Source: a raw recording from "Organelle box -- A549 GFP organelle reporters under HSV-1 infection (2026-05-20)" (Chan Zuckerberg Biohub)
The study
Live A549 human lung adenocarcinoma cells, each well carrying one GFP-tagged organelle marker, are left uninfected or given mCherry-tagged herpes simplex virus 1 (HSV-1) at MOI 3 and imaged on a spinning-disk confocal.

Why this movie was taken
It is one recording of a collection made to follow organelle reporters with and without infection; it was not chosen for what it shows. This is a virus-treated field; uninfected fields of the same marker come from well A3. Four panels show one field. Top left: GFP-tagged LAMP1 (lysosome marker), a maximum projection that may not span the cells' whole depth. Top right: label-free phase, one plane. Bottom left: the virus's mCherry, which fills infected cells, one plane. Bottom right: Hoechst (DNA), one plane. There are 8 frames, at 0, 3, 6, 9, 12, 15, 18 and 21 h after virus was added; 0.349 µm per pixel. Cells can move, divide or detach unseen between frames. Fluorescence is shown with gamma 0.7 and fixed contrast, and the brightest parts can saturate. Bleaching, drift and focus are uncorrected.

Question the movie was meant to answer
Do the LAMP1 signal, cell shape, viral mCherry and DNA stain change over 21 h after virus is added, and if so when and in which cells?

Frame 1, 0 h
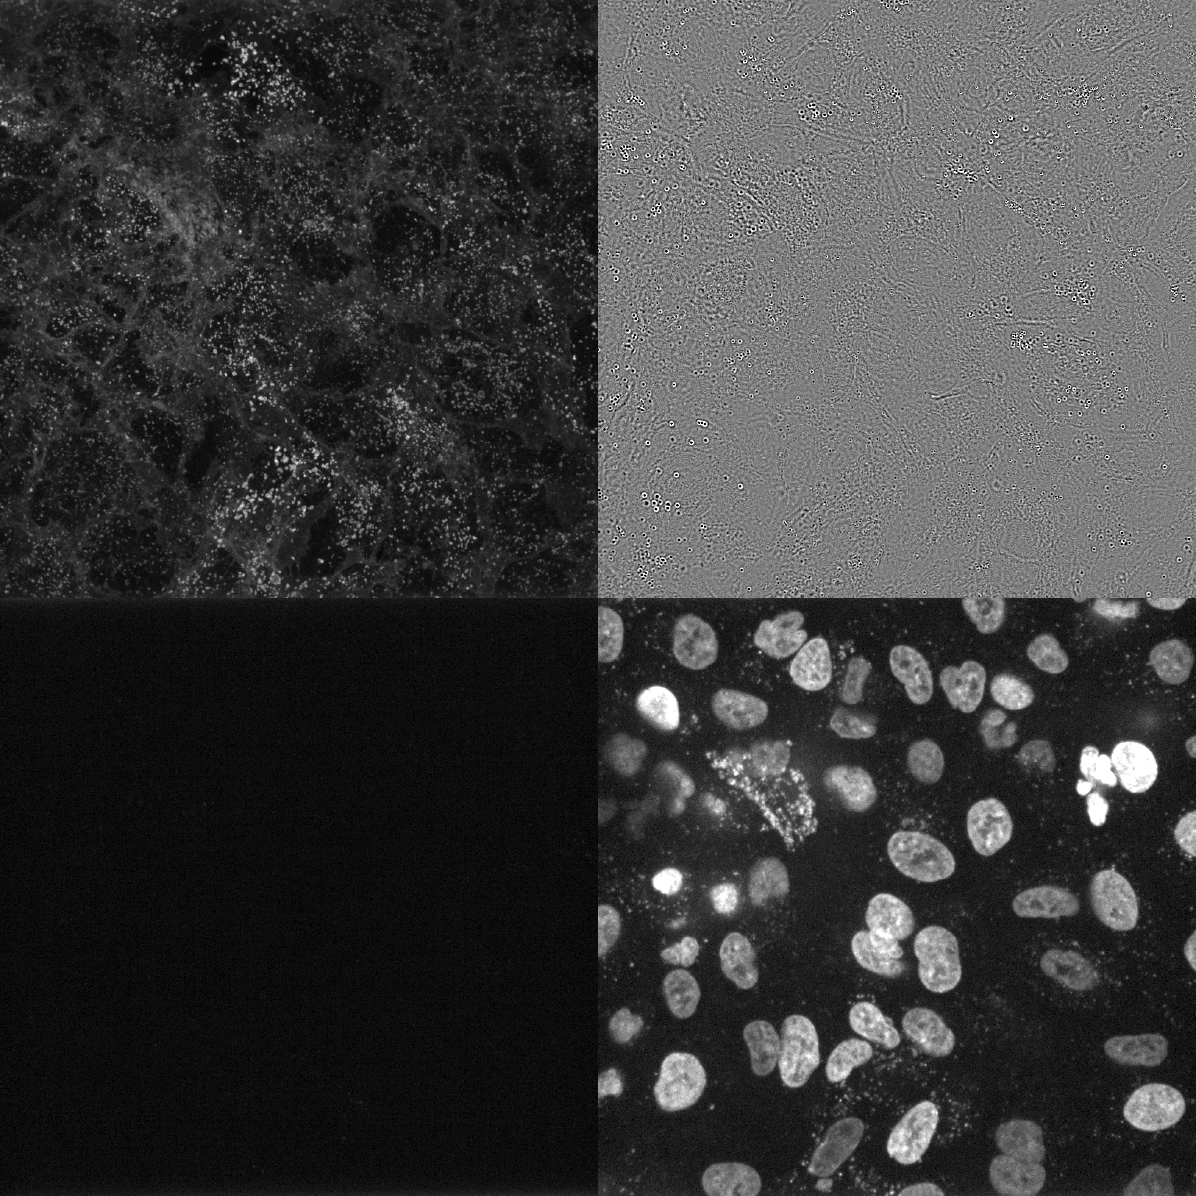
These A549 cells form a flat, nearly confluent epithelial layer, and their lysosomes are still those of cells that show no infection. LAMP1 is a heavily glycosylated membrane protein that reaches lysosomes through the Golgi and endosomes, partly via the cell surface. LAMP1-GFP accordingly marks thousands of separate puncta across the field, dispersed in some cells and larger and more crowded in others, over a faint haze and fine edges that probably include plasma membrane.

HSV-1 fuses with the cell, sends its capsid along microtubules to a nuclear pore and releases its DNA into the nucleus. There it transcribes genes in sequence, replicates in compartments that push host chromatin aside, and later buds through cell membranes. The experiment asks how lysosomes fare as this proceeds. mCherry is absent everywhere, as expected before incoming genomes have been expressed; it cannot show which cells have already bound virus.

Most nuclei are smooth ovals with textured chromatin and dark nucleoli, the interphase baseline. Several are lobed, and a few are compact or split into very bright pieces; these could be dying, just out of mitosis or simply multilobed, and one time point cannot tell. One cell holds dense Hoechst-positive cytoplasmic granules, perhaps dye trapped in acidic vesicles or engulfed DNA. Phase shows spread cells with clusters of refractile droplets or vesicles.

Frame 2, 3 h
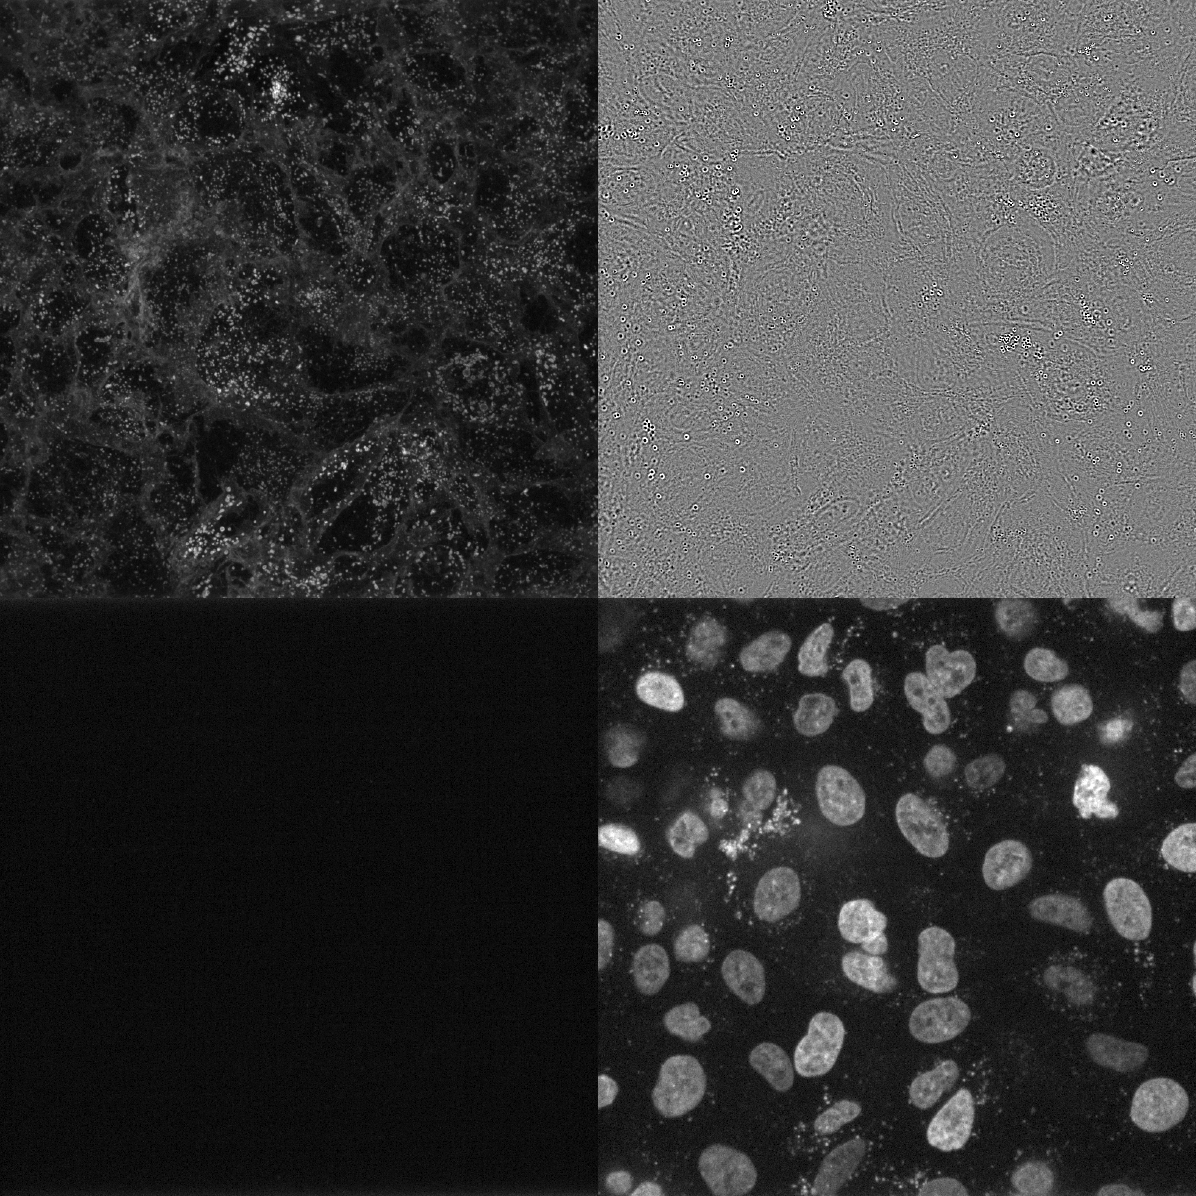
The layer shows no sign of infection yet: mCherry is still absent from every cell. In other HSV-1 studies, immediate-early and early genes are already active by 3 h, so viral transcription may have begun, with too little reporter made or matured to detect. Nuclei keep textured chromatin and dark nucleoli, with no obvious cleared replication compartments or chromatin pushed to the rim.

Lysosomes remain separate LAMP1 puncta, and their denser groups have shifted as cells crawl and rearrange. That is ordinary epithelial motility and vesicle transport, not a layer-wide lysosomal response.

The Hoechst-granule cell has drawn its granules into tighter clumps. Where bright nuclear pieces lay beside a bright round nucleus there is now one bright lobed nucleus with visible chromatin texture, which reads better as a multilobed nucleus that has turned or come together than as dying fragments; its round neighbour is not seen in this plane. Two other compact bright nuclei are also gone, with two small, dimmer round ones nearby; if these are the same cells, they may have been decondensing after mitosis.

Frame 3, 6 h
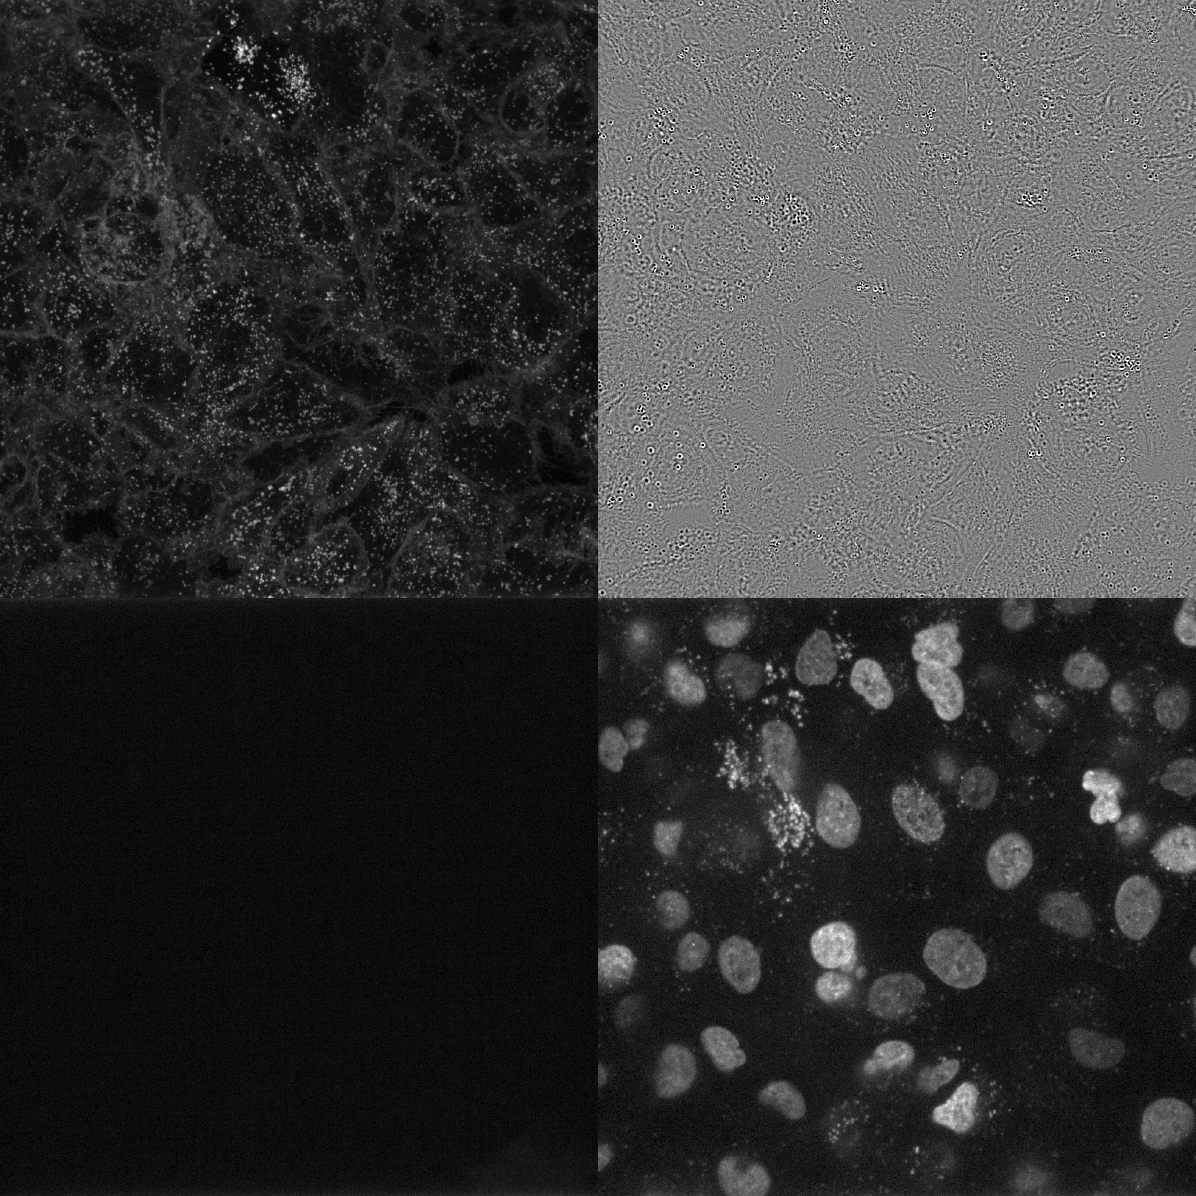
The first viral gene expression is now detectable: one cell at the field edge carries faint mCherry, far too weak to stand out by eye but clearly above the even background elsewhere. All other cells remain dark, so most genomes are still silent or below detection. Onset times that differ by more than 3 h between neighbours are normal for HSV-1 even after one shared inoculation [PMC5671993].

The layer is beginning to loosen. Small gaps, still under 1% of the field, have probably opened where phase is featureless and LAMP1 is missing, while LAMP1-marked borders trace rounder outlines and converging membrane folds. Ordinary crawling could open gaps this small, although uninfected fields that began with gaps are closing them over the same hours, which favours an effect of infection.

Several nuclei have a more even Hoechst stain with indistinct nucleoli, while others keep coarse chromatin. Viral reorganisation of the nucleus is possible, though a shifted focal plane could do the same.

Lysosomes are still separate puncta, with two compact clusters persisting in one area. The clumped Hoechst granules have dispersed into discrete grains flanking a nucleus. The largest group coincides with refractile vesicles and a LAMP1-rich haze, favouring dye or engulfed DNA held in endolysosomes; the tighter clumping noted at 3 h was temporary.

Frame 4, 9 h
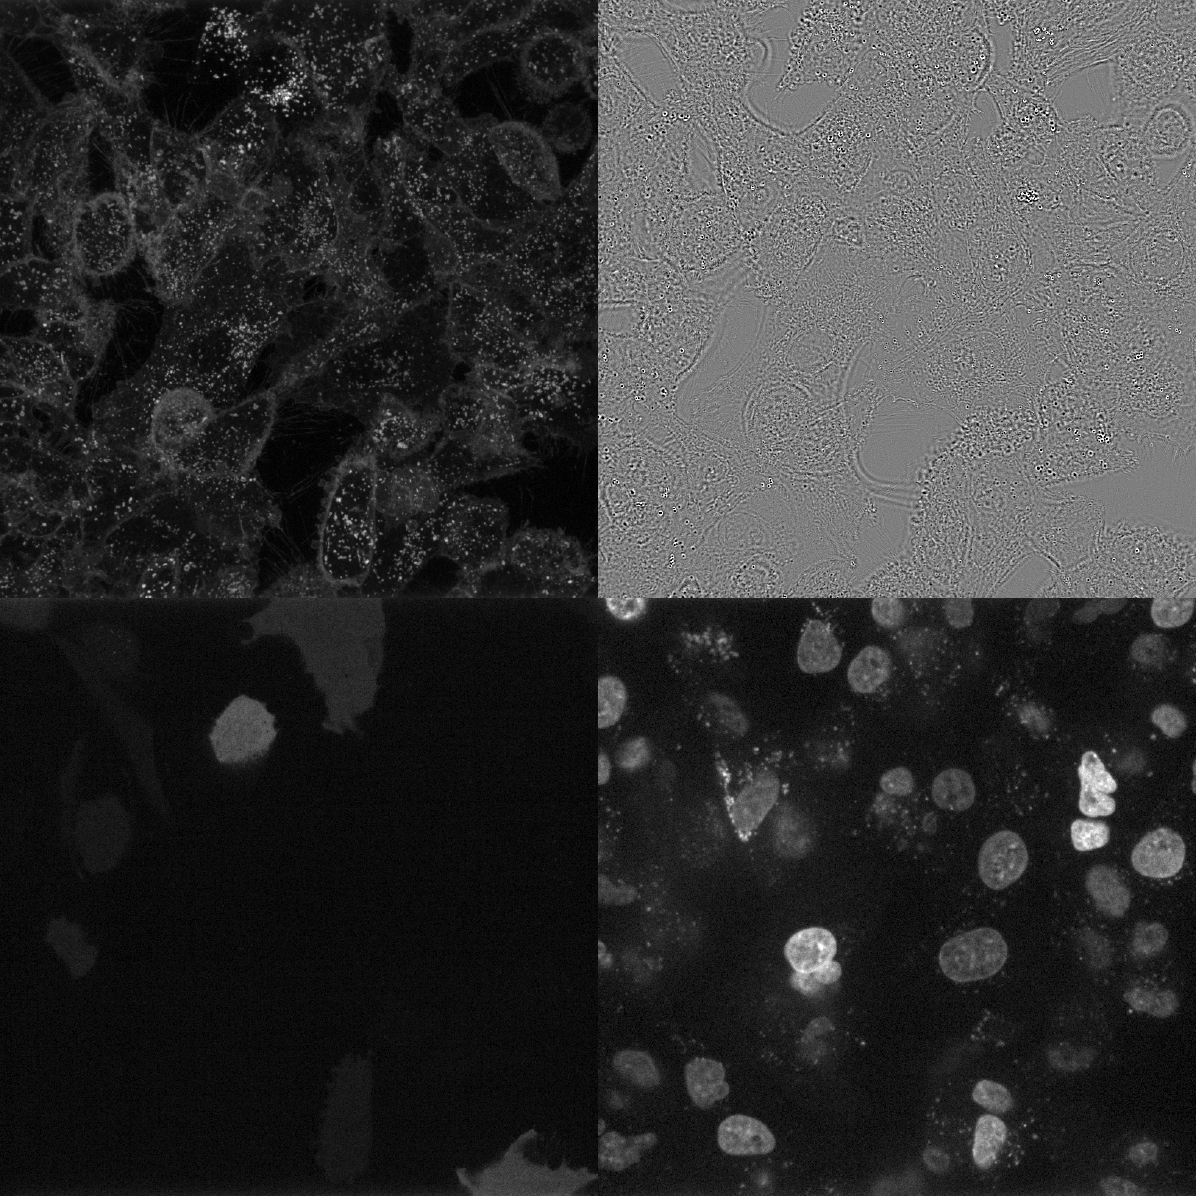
Viral gene expression has become obvious: between 6 and 9 h mCherry rose strongly at the site of the faint 6 h cell and came on in others, making roughly ten positive cells, with one compact cell the brightest. At MOI 3 most cells should have received virus, so this spread probably reflects differing genome numbers and replication speeds.

The layer is now clearly pulling apart. Cell-free gaps have grown to about a tenth of the field, and thin LAMP1-marked retraction fibres span some of them, meaning cells withdrew while still anchored. Uninfected layers do not open this way over the same hours. Two positive cells are outlined by LAMP1, but similar rounded outlines occur in mCherry-dark cells. Infection may precede detectable reporter, or neighbours may respond indirectly.

Lysosomes remain discrete puncta. The brighter outlines probably show plasma-membrane LAMP1 seen through steeper cell sides; lysosome exocytosis is possible but unproven. Many in-focus nuclei keep nucleoli and textured chromatin, so the nuclear evening suspected at 6 h has not become general. Fewer Hoechst granules and blurred nuclei may reflect altered cell height or focus.

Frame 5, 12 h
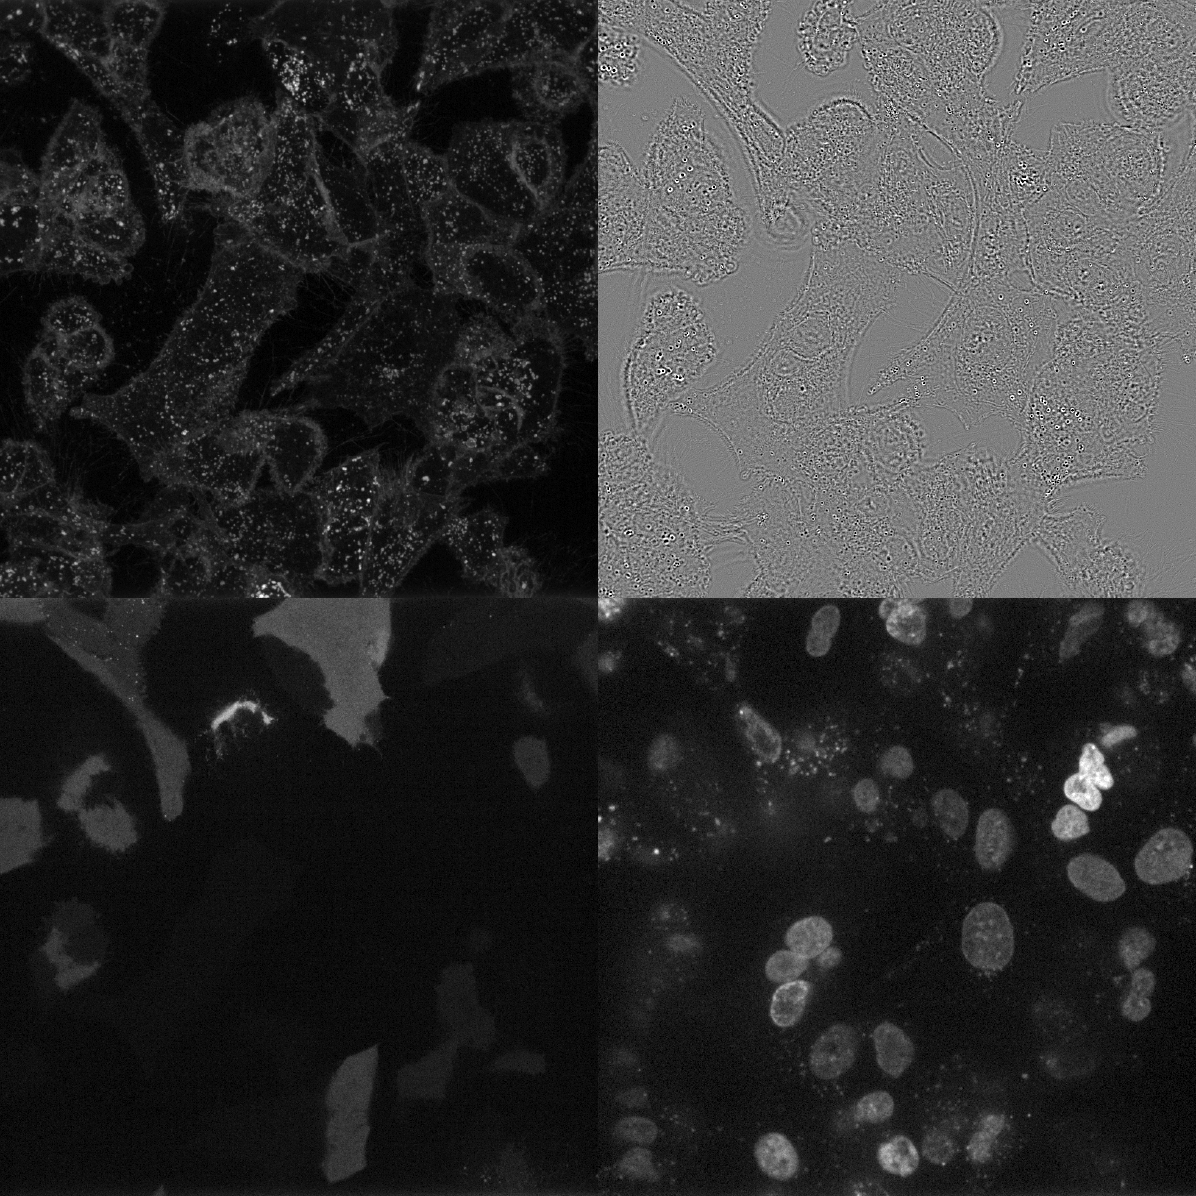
Infection is deepening and spreading unevenly. Most cells positive at 9 h hold more mCherry, most clearly the long tailed cell, whose upper part now contains small mCherry puncta, and several others have newly switched on, including cells in the more cohesive half of the layer. The bottom-edge cell, first to be detected at 6 h, is an exception: its strong mCherry has gone from the field, so it probably detached, lifted or withdrew beyond the edge, leaving only a dim, contracted cell nearby.

In the tailed cell the nucleus now has chromatin at its rim and a darker interior, as expected when viral replication compartments displace host DNA. A similar nucleus lies in the broad central cell, whose mCherry is only just above background, so nuclear change can become visible while the reporter is still very low.

Gaps have merged to about a fifth of the field, leaving retracted cells in rounded islands where infection appeared early. The brightest 9 h cell now shows mCherry only as a crescent along one edge, and neighbouring cells as ragged patches smaller than their LAMP1 outlines. They have probably rounded and lifted, so the single plane cuts only their attached parts; blurred nuclei nearby fit this. One mCherry-dark cell near the top has rounded into a ring of blebs around a still smooth nucleus.

Lysosomes remain discrete puncta in infected and dark cells alike. One of the persistent compact clusters has largely dispersed or moved.

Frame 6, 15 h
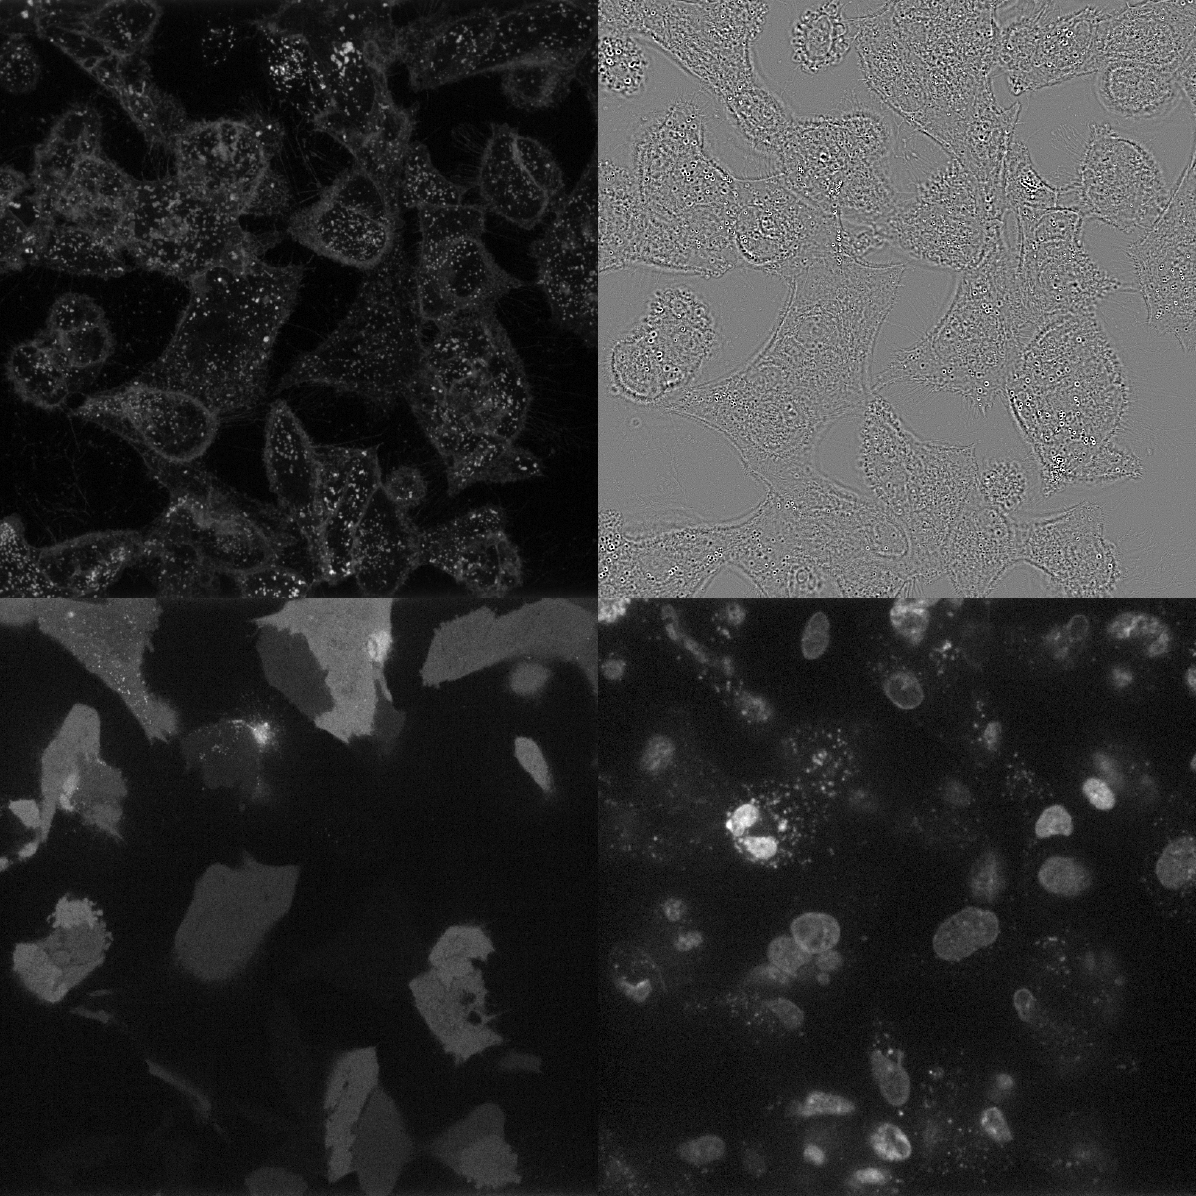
Infection is recruiting later cells while early ones keep contracting. The broad cell that was almost dark at 12 h and the elongated one near the top edge now contain clear mCherry, as do several of their neighbours, fitting staggered viral expression or some secondary spread. Rim-weighted chromatin occurs in that broad cell and in a dim, newly positive cell beside the brightest one, consistent with replication compartments filling nuclei.

The long tailed cell has drawn in its tail and keeps the mCherry puncta already seen at 12 h, perhaps reporter aggregates or acid-resistant mCherry in lysosomes. The former crescent cell is now a faint patch with one bright, fibre-fringed corner, probably its remaining adhesion.

A mCherry-dark cell has very bright nuclear material in two lumps, surrounded by Hoechst granules. Its LAMP1 border and lysosomes are intact, so a multilobed nucleus or engulfed debris is as likely as death, and none of these is demonstrably viral.

Gaps now take up more than a quarter of the field. Lysosomes stay punctate. More cells have rounded LAMP1 borders, and large puncta have gathered in the bright upper cell.

